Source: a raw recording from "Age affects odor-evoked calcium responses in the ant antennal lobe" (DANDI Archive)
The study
The authors image odour-evoked calcium signals in the antennal lobe of living clonal raider ants (Ooceraea biroi) of about two weeks (nurse-like) or two months (forager-like), given one of five general odorants, one of two alarm pheromones, or paraffin oil solvent.

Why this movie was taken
It is one of many recordings collected to compare odour coding between ages; it was not chosen for what it shows. The ant is a 60-day-old worker given 48% propionic acid, a general odorant, triggered from 2.4 to 7.4 s. GCaMP6s reports calcium in Orco-positive olfactory sensory axons in the glomeruli. Right antennal lobe; up is lateral, right is anterior. Two-photon imaging, 40 volumes 1.21 s apart, 0 to 47.18 s; 0.385 µm per pixel. Top row: mean of 4 planes 25-70 µm deep; bottom row: mean of 4 planes 85-130 µm deep; other depths are missed. Left: fluorescence, with contrast set separately for each row. Right: smoothed change from the mean of the first 3 volumes (dark grey none, brighter a rise, black a fall). Planes are aligned in x and y only; depth motion and bleaching remain and can cause flicker, mottling or dimming.

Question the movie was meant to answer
Does calcium in the antennal lobe change around the odour pulse in this older ant, and if so where, when and for how long?

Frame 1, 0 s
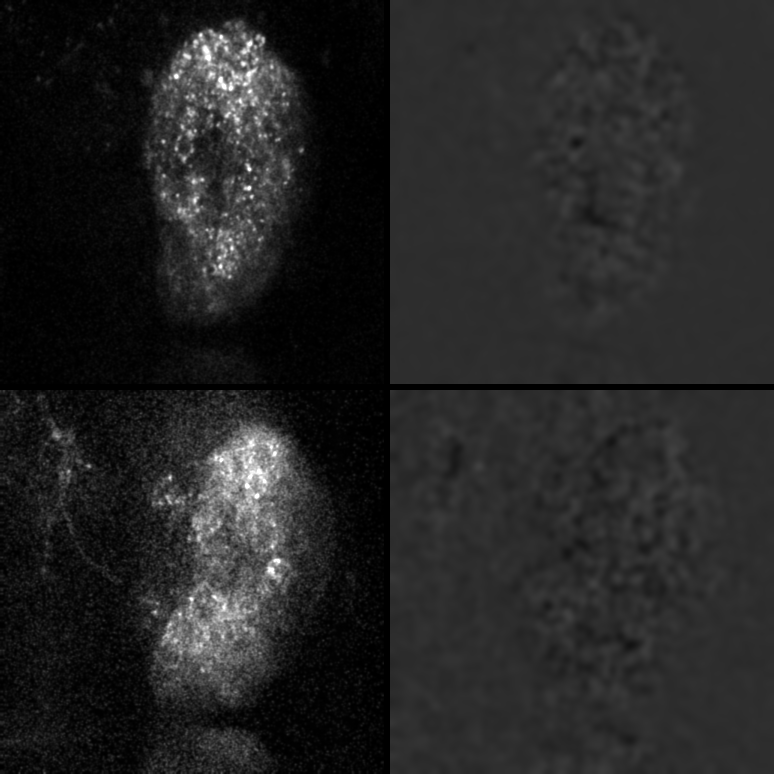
The antennal lobe is the ant's first olfactory relay, and here it is at rest, 2.4 s before propionic acid is triggered. Sensory neurons in the antenna send axons into it, and axons carrying the same receptor generally converge on one glomerulus, where they synapse onto projection neurons and local interneurons. Clonal raider ants have about 500 glomeruli, reflecting their expanded odorant receptor family. Orco is the co-receptor those receptors need, so GCaMP6s here reports calcium in the input axons and their terminals, not in their targets. If the acid drives particular receptors, spikes should open presynaptic calcium channels and brighten the matching glomeruli; inhibition could lower calcium instead.

Resting axon terminals pack the oval lobe with bright puncta at the shallow depths, densest laterally, around a dimmer core that probably holds fewer labelled terminals. Deeper, the labelled neuropil forms lateral and medial masses, and thin branched processes of uncertain identity lie posterior to it. This resting brightness reflects axon density and sensor level as well as calcium, so bright glomeruli are not necessarily active. No glomerulus-sized change stands out at either depth, only fine mottling, although this volume is part of its own baseline.

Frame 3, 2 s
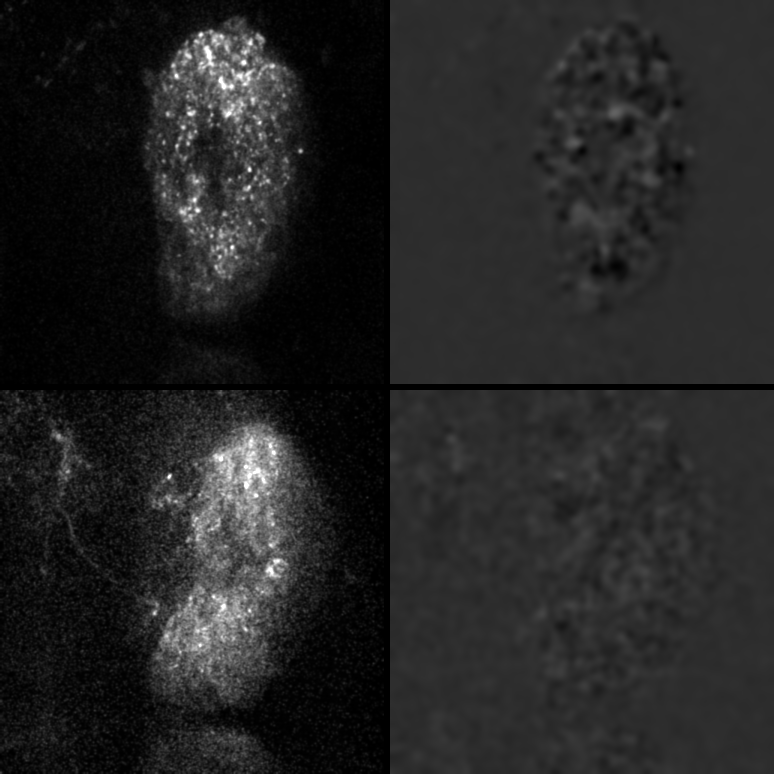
The input axons show no convincing odour response yet. This volume falls right at the trigger, and the acid still has to reach the antenna, bind receptors and start spikes that travel to the lobe.

The shallow terminals have become more mottled, but small rises and falls lie side by side throughout the neuropil rather than filling whole glomeruli. A medial cluster of terminals reads slightly above baseline at 1 s and clearly below it now. That could be a brief drop in calcium. More likely the brain shifted slightly in depth, perhaps through muscle activity or haemolymph pumping in the living ant, because the puncta and the outline of the lateral lobe also change as if a neighbouring slice had come into view. Deeper axons stay nearly flat, which argues against a lobe-wide calcium change.

This is the last baseline volume, so these fluctuations set the level a real response must exceed.

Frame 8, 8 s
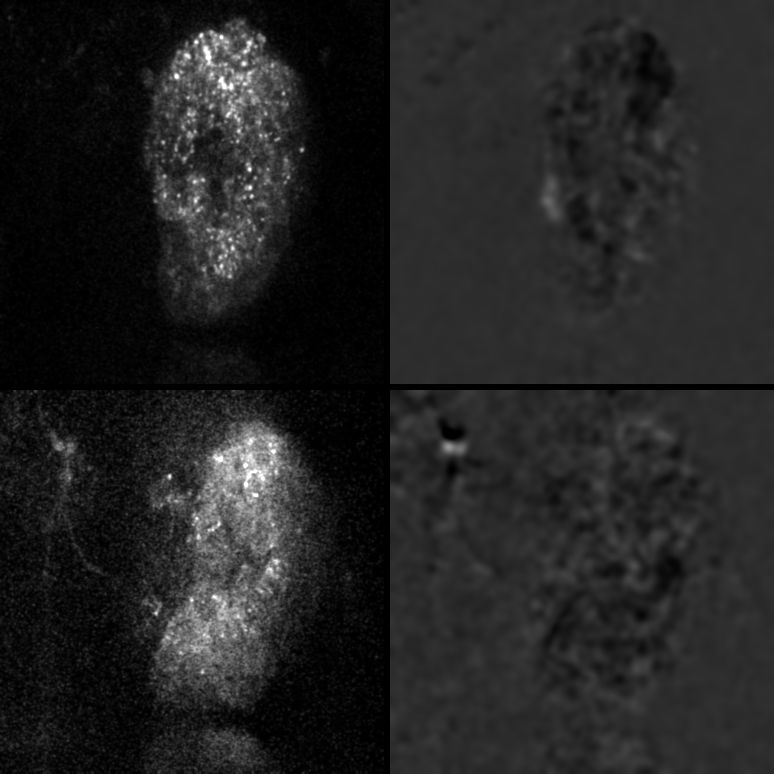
The input axons give no clear glomerular response by 8 s, about 1 s after the nominal end of the propionic acid pulse. By 4 s the medial terminals had returned near baseline, so their dip at 2 s was brief, which fits movement better than sustained inhibition. The window for a response is still open: in another recording of this ant with the same acid, a shallow anterolateral glomerulus starts to brighten only at about 7–8 s.

From about 5–6 s, slower changes build up here. Shallow anterolateral terminals, close to that glomerulus, dim by about 15% instead. A patch about 6 µm wide at the lobe's posterior border has brightened gradually to about 40% above baseline, beside a dimming neighbour. It could be a weakly activated glomerulus, and the dimming could be inhibition. However, deeper structures are changing too: the posterior branched process shows a rise flanked by falls, and the ring of puncta at the lobe's deep anterior edge loses its shape and about a fifth of its signal. Calcium should not displace anatomy, so the brain is probably tilting or drifting in depth, perhaps because the ant moved. The posterior patch remains the one candidate rise; a calcium response should decay while the anatomy stays put.

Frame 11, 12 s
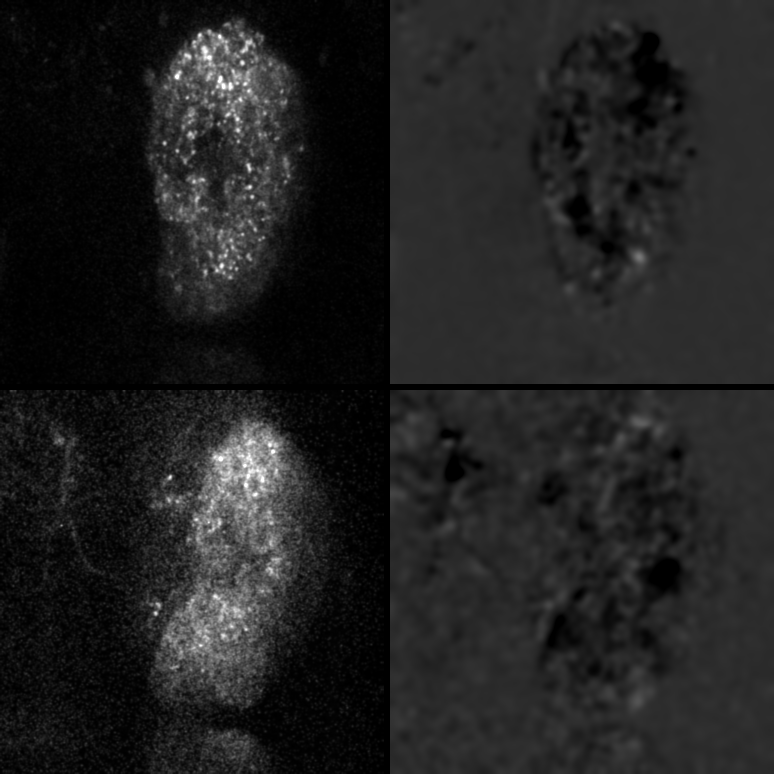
The labelled axons now dim across the lobe: by 12 s the shallow neuropil has lost about 11% of its signal and the deep neuropil about 8%, mostly since 8 s. Such broad dimming, also seen when this ant received an alarm pheromone, fits depth motion or bleaching better than inhibition of chosen receptor types.

The posterior candidate halves between 8 and 10 s and is weak by 12 s. That gradual decay could be calcium being cleared from terminals by pumps and exchangers. The branched process behind the deep lobe loses its own rise in a single step from 8 to 10 s, so tissue shift remains a rival explanation.

A small medial spot of shallow terminals, 4–5 µm wide, does the opposite: it starts to brighten at 8 s and nearly doubles its signal by 11–12 s. This is a better-timed candidate for a delayed odour response, but one or two puncta sliding into the sampled planes could also switch on this quickly. Shallow anterolateral terminals are about 30% down. At the deep anterior edge, the ring of puncta dims steadily into a compact fall 13 µm wide, roughly a glomerulus; reduced axonal calcium is possible there, but lost structure could do the same.

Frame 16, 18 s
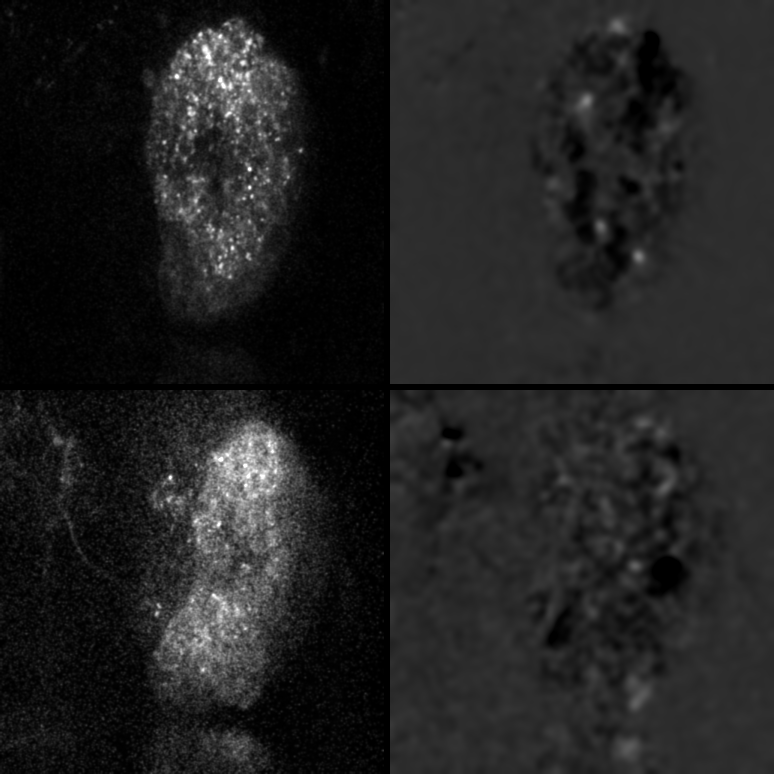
The input axons show slow local rises against a still dim lobe about 11 s after the pulse. The medial spot keeps the near doubling it reached by 12 s. A new posterolateral spot, 5 µm wide, climbs from about 20% below baseline at 12 s to about 50% above it at 18 s, with weaker rises at the lateral rim and a second medial site. These patches are narrower than the falls but stronger in relative terms. Their onsets are staggered, which neither a shared stimulus nor one rigid tissue step predicts simply; receptors activated slowly, or puncta drifting into the sampled planes, remain possible.

The compact fall at the deep anterior edge holds its place and deepens to about 40% by 18 s as its ring of puncta fades. Long inhibition of one receptor type could keep terminal calcium low, but displaced terminals explain the fading puncta more simply. Shallow anterolateral and posteromedial terminals also stay dim. Deep medial rises lie on both sides of the gap separating the lobe from adjacent tissue, and a similar pair appears when this ant receives an alarm pheromone, so they are not specific to the acid. The cluster of puncta behind the deep lateral mass partly recovers from its dip at 12–13 s, so not every loss is permanent bleaching.

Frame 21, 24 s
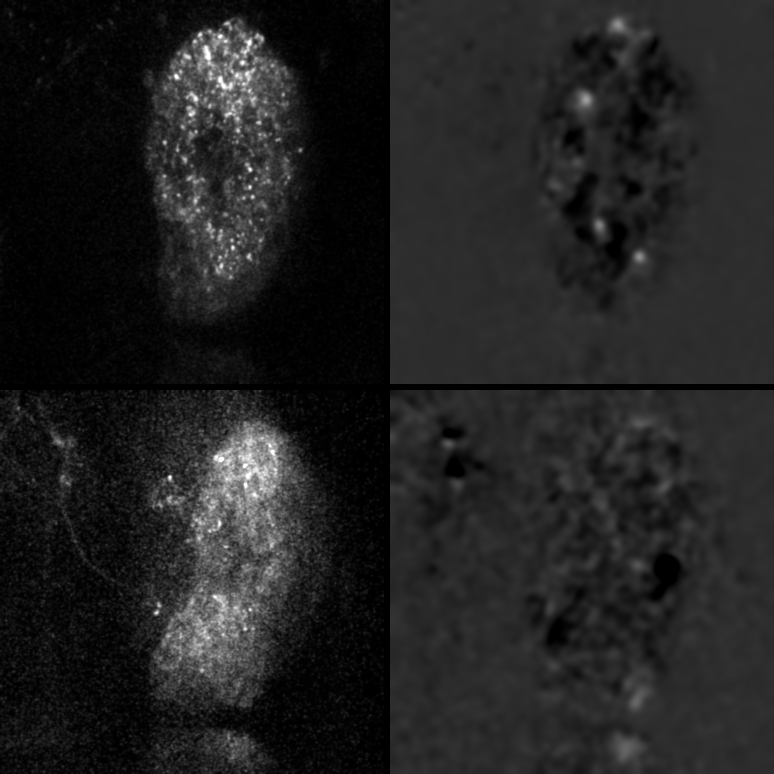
The input axons carry the same local pattern through 24 s, almost 17 s after the pulse, with no new wave of calcium but with the rises still growing. The shallow posterolateral spot goes from about 50% to 75% above baseline between 18 and 24 s, the second medial site climbs too, the lateral rim reaches about 20%, and the first medial spot stays near double.

Puncta drifting into the sampled planes could do this, but a slow calcium rise cannot be set aside. When this ant received the same acid in another recording, its anterolateral glomerulus doubled and stayed bright to the end, and terminals near the rim and posterolateral sites rose too. With an alarm pheromone these sites showed no rise, despite tissue change of similar size. Calcium in Orco axons can also outlast a 10 s odour in flies (PMC5960692). Persistence alone therefore does not rule out the acid.

The strongest shallow anterolateral fall partly recovers by 24 s, so bleaching alone cannot explain it; returning structure or recovering calcium could. The deep anterior fall still holds its place, only changing outline and narrowing slightly; displaced terminals or lasting inhibition of one glomerulus could keep it dark. The fall at the posterior edge of the deep medial mass merely waxes and wanes between volumes.

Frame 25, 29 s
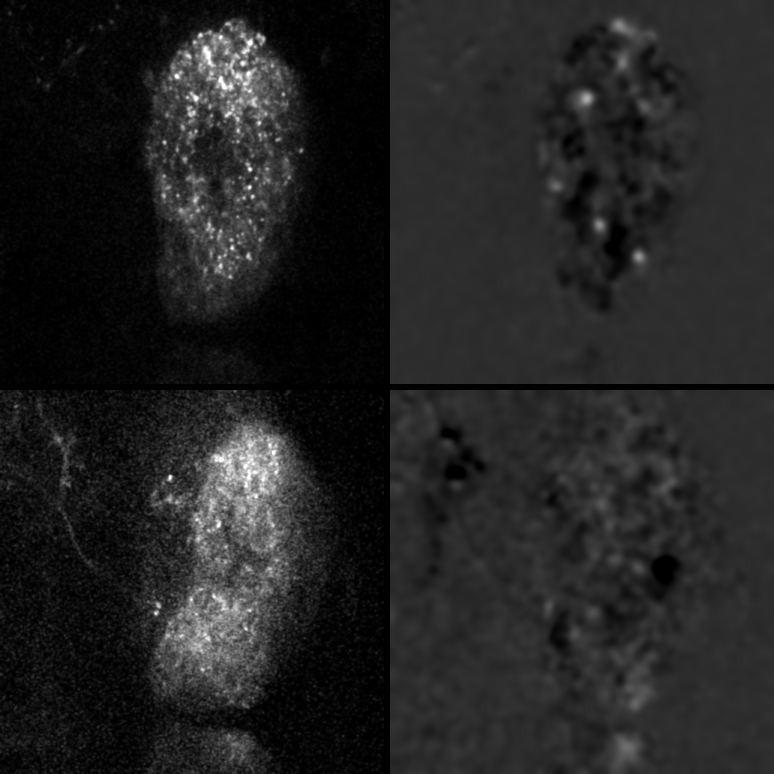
The input axons mostly keep the local pattern they had at 24 s, almost 22 s after the pulse, and no new response appears. The small shallow rises at the posterolateral, medial and lateral-rim sites stay in place without spreading or decaying; the rim still climbs, to about a third above baseline, while the posterolateral spot levels off near 80%. A deep anterolateral rise, weakly present since about 16 s, peaks at 28 s and eases by 29 s, so its peak is volume-to-volume flicker on a small lasting offset.

The deep anterior fall loses its small medial tail after 24 s but keeps its core, about 40% down, so whatever removed that signal has not reversed; displaced terminals remain likelier than inhibition. Outside the lobe, the branched posterior process changes its visible outline, while a fine fibre at shallow depth becomes clearer by 28–29 s. Both probably reflect slight tissue movement through the sampled planes. Shallow anterolateral terminals have recovered to within about 10% of baseline and a small patch among them now reads above it, again arguing against bleaching as the sole cause of their dimming.

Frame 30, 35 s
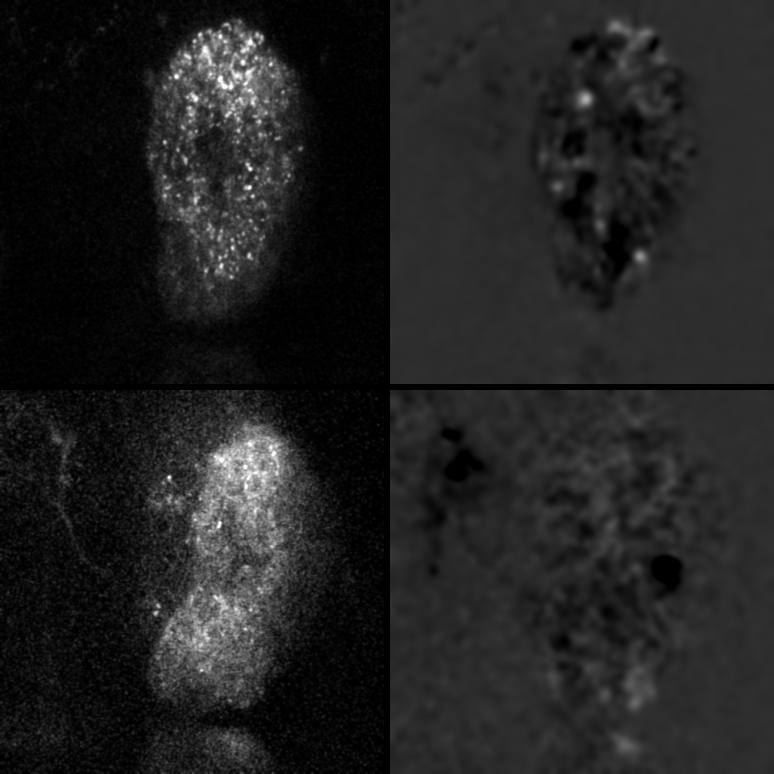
The input axons show no new odour-linked change almost 28 s after the pulse; the lobe keeps its earlier local pattern, and the new change looks mechanical. At 35 s the shallow terminals show many fine rises and falls side by side, especially along the anterior flank, and puncta look less crisp. In the same volume, the fine fibre outside the lobe fades and leaves falls along its course, and the posterior branched process dims further. Such changes inside and outside the lobe suggest that the brain shifted slightly, not that one receptor type changed its firing.

The shift offers a test of the standing rises. The posteromedial rise halves at 35 s, from about 80% to 40%, as a punctum at the edge of a sampled plane would. The posterolateral rise stays near 90% and the medial spot near double, so they are less sensitive to this movement, though not proved to be calcium. Patchy dimming in the deep medial mass is more extensive at 33–35 s but varies between volumes, so slow bleaching or drift could contribute. The deep anterior fall holds its place, only changing outline; this continues to favour displaced terminals, without ruling out lasting low calcium.

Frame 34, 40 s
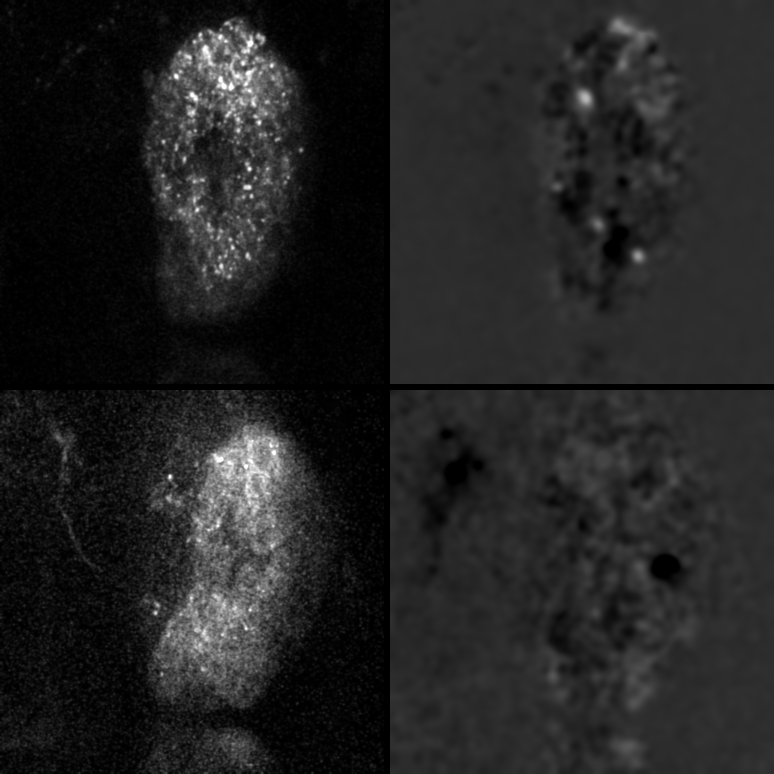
The input axons hold their standing rises about 33 s after the pulse, with no new response, and part of the 35 s disturbance has reversed. The fine shallow falls along the anterior flank ease by 40 s, while the faint fibre outside the lobe reappears and the falls along it weaken. Recovery inside and outside the lobe together fits tissue moving back towards its earlier depth, rather than receptor axons changing their firing.

Shallow anterolateral terminals, 30% down at 12–16 s, now read slightly above baseline, and the rise at the lateral rim has spread anteriorly to about 10 µm across. In the deep medial mass, patchy falls peak at 36 s and are milder by 40 s, so they are not simple progressive bleaching. The shallow posteromedial fall weakens at 36–38 s, deepens at 39 s and partly eases again, too erratic for slow calcium clearance. The medial fall persists between two small rises, as displaced puncta could produce. The posterolateral rise, now close to double, and the deep anterior fall also hold their places; lasting local calcium changes remain possible there, but this recording alone cannot tie them to the acid.

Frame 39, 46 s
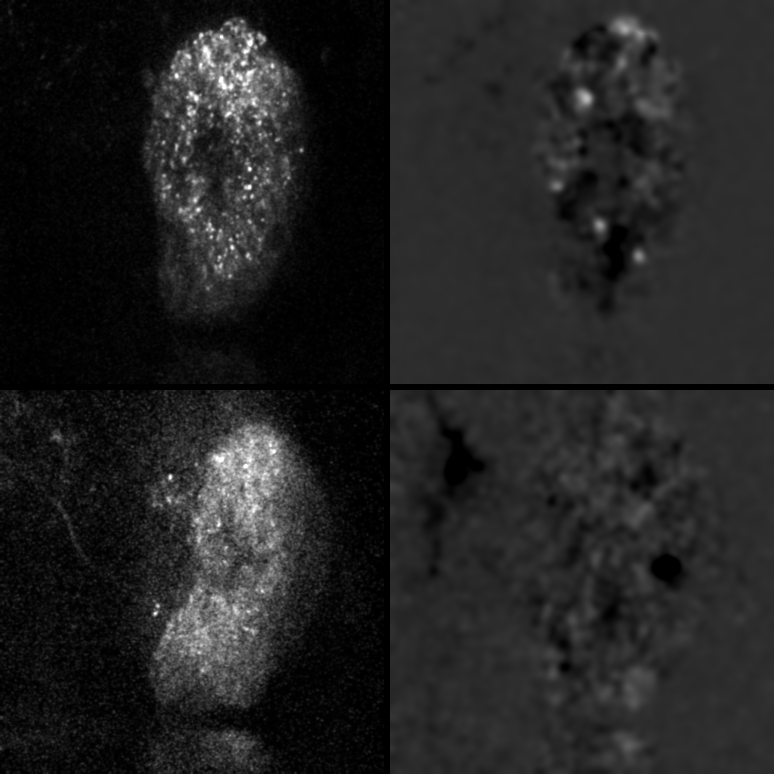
The input axons end their slow changes on a plateau almost 39 s after the pulse, close to the end of the recording. The shallow posterolateral and medial rises stay near double and the deep anterior fall stays about 40% down. None has decayed, so decay cannot be used to tie them to the acid; a response as long-lasting as this ant showed in another acid recording would look much the same here.

The deep medial mass changes its patchy pattern from volume to volume without a sustained trend. Outside the lobe, the upper part of the posterior branched process nearly disappears by 46 s while a lower segment stays visible, and the fine shallow fibre dims again. Uneven loss along one process suggests renewed tilt or depth movement, although bleaching may add to it.

Overall, this older ant shows no broad or brief response to propionic acid in the sampled planes, only small lasting rises that could be weak responses or displaced puncta. The acid may act mainly through neurons this sensor misses: in flies and mosquitoes many carboxylic acids are detected by ionotropic receptors (PMC8575457, PMC10313001), although some ant neurons co-express Orco with Ir8a (PMC11160473). Movement or unsampled depths may also hide responses; one recording cannot attribute this to age.

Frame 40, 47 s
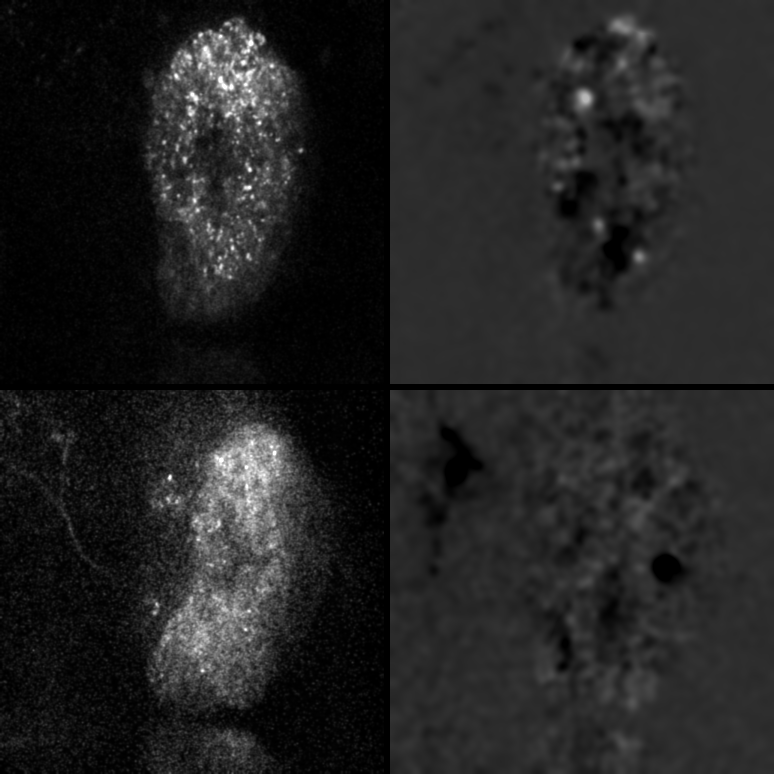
The input axons end the recording with their local pattern intact and no new response, almost 40 s after the pulse. The shallow posterolateral rise, now double its resting signal, and the compact deep anterior fall stay in place. The shallow posteromedial fall deepens again and the small medial rise beside it weakens, both within the flicker seen before.

The clearest change is outside the lobe. The thin posterior process regains much of its visible length in one volume, with its upper part, a side branch and its extension toward the lobe coming back into view. Bleached sensor would not recover this way, so this part of the 46 s loss was probably depth movement. Its base still reads well below baseline, so the tissue has not fully returned to its starting position. The deep medial mass shows slightly longer patchy falls, also within its earlier variation. The movie therefore ends without deciding whether the lasting rises are weak responses to the acid or displaced puncta.

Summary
Antennal sensory neurons send Orco-positive axons into the antennal lobe, where axons sharing a receptor generally converge on one glomerulus. Spikes let calcium into their terminals, so GCaMP6s should brighten the glomeruli tuned to an odour. In this older ant, the terminals were punctate and nearly flat at 0 s, apart from fine mottling and a brief medial dip at 2 s. Propionic acid, triggered from 2.4 to 7.4 s, evoked no broad rise. Instead the whole lobe dimmed, by about 12% in shallow and 9% in deep neuropil at 13–15 s, and then mostly recovered. Shallow anterolateral terminals fell about 30% and returned to slightly above baseline after 35 s. A ring of puncta at the deep anterior edge lost about 40% between 7 and 17 s and never recovered. A posterior patch rose to about 40% at 8 s and faded by 13 s. Small shallow spots then rose and stayed: a medial one from 8–11 s, a posterolateral one from about 15 s, both near double by the end, and a weaker lateral rim. The process outside the lobe repeatedly changed visible shape, so tissue movement probably produced many of these changes.

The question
The movie answers partly. Calcium may have risen in a few small groups of shallow terminals, starting 1–8 s after the pulse and lasting to the end, but displaced puncta could look the same. Slow onset and lack of decay do not exclude the acid: in another recording of this ant with the same acid, an anterolateral glomerulus began to rise at 7–8 s, doubled and stayed bright, and terminals near the rim and posterolateral sites rose too. With an alarm pheromone these sites did not rise, although the tissue changed about as much. That glomerulus's position dims here instead, so the response was not repeated. The lobe-wide dimming and the deep rises beside the medial gap also occurred with the alarm pheromone, so they are not specific to the acid. The posterior patch has response-like timing but is small and lies on the lobe's border, beside a fall. There was no solvent recording to compare, unsampled glomeruli remain possible, and one ant says nothing about age.

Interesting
1. The medial and posterolateral spots nearly double and stay up. They could be axon terminals with very long calcium responses to a strong acid dose; confidence is low, because they are only 4–8 µm wide and may be puncta entering the sampled planes. Full depth stacks, a calcium-insensitive label in the same axons, and repeated acid and solvent trials would separate these.

2. The deep anterior ring, roughly glomerulus-sized at about 13 µm, goes dark from about 7 s and stays dark while many neighbouring terminals keep their places. It could be one receptor type with high resting calcium that is lastingly suppressed; confidence is low, since displacement is likelier. The same tests apply.

3. Shallow anterolateral terminals dip and recover near the place where a glomerulus responded to the acid in this ant's other recording. Adaptation, poor odour delivery or a shift in depth could remove the response; inhibition with rebound is a further guess. Confidence is low; repeated pulses with depth correction would test it.

4. Thin branched processes lie outside the lobe. They could be axons, other cells expressing the sensor, or autofluorescent tissue such as tracheae. Imaging ants without the sensor, then antibody staining for GCaMP and neuronal markers, could identify them.

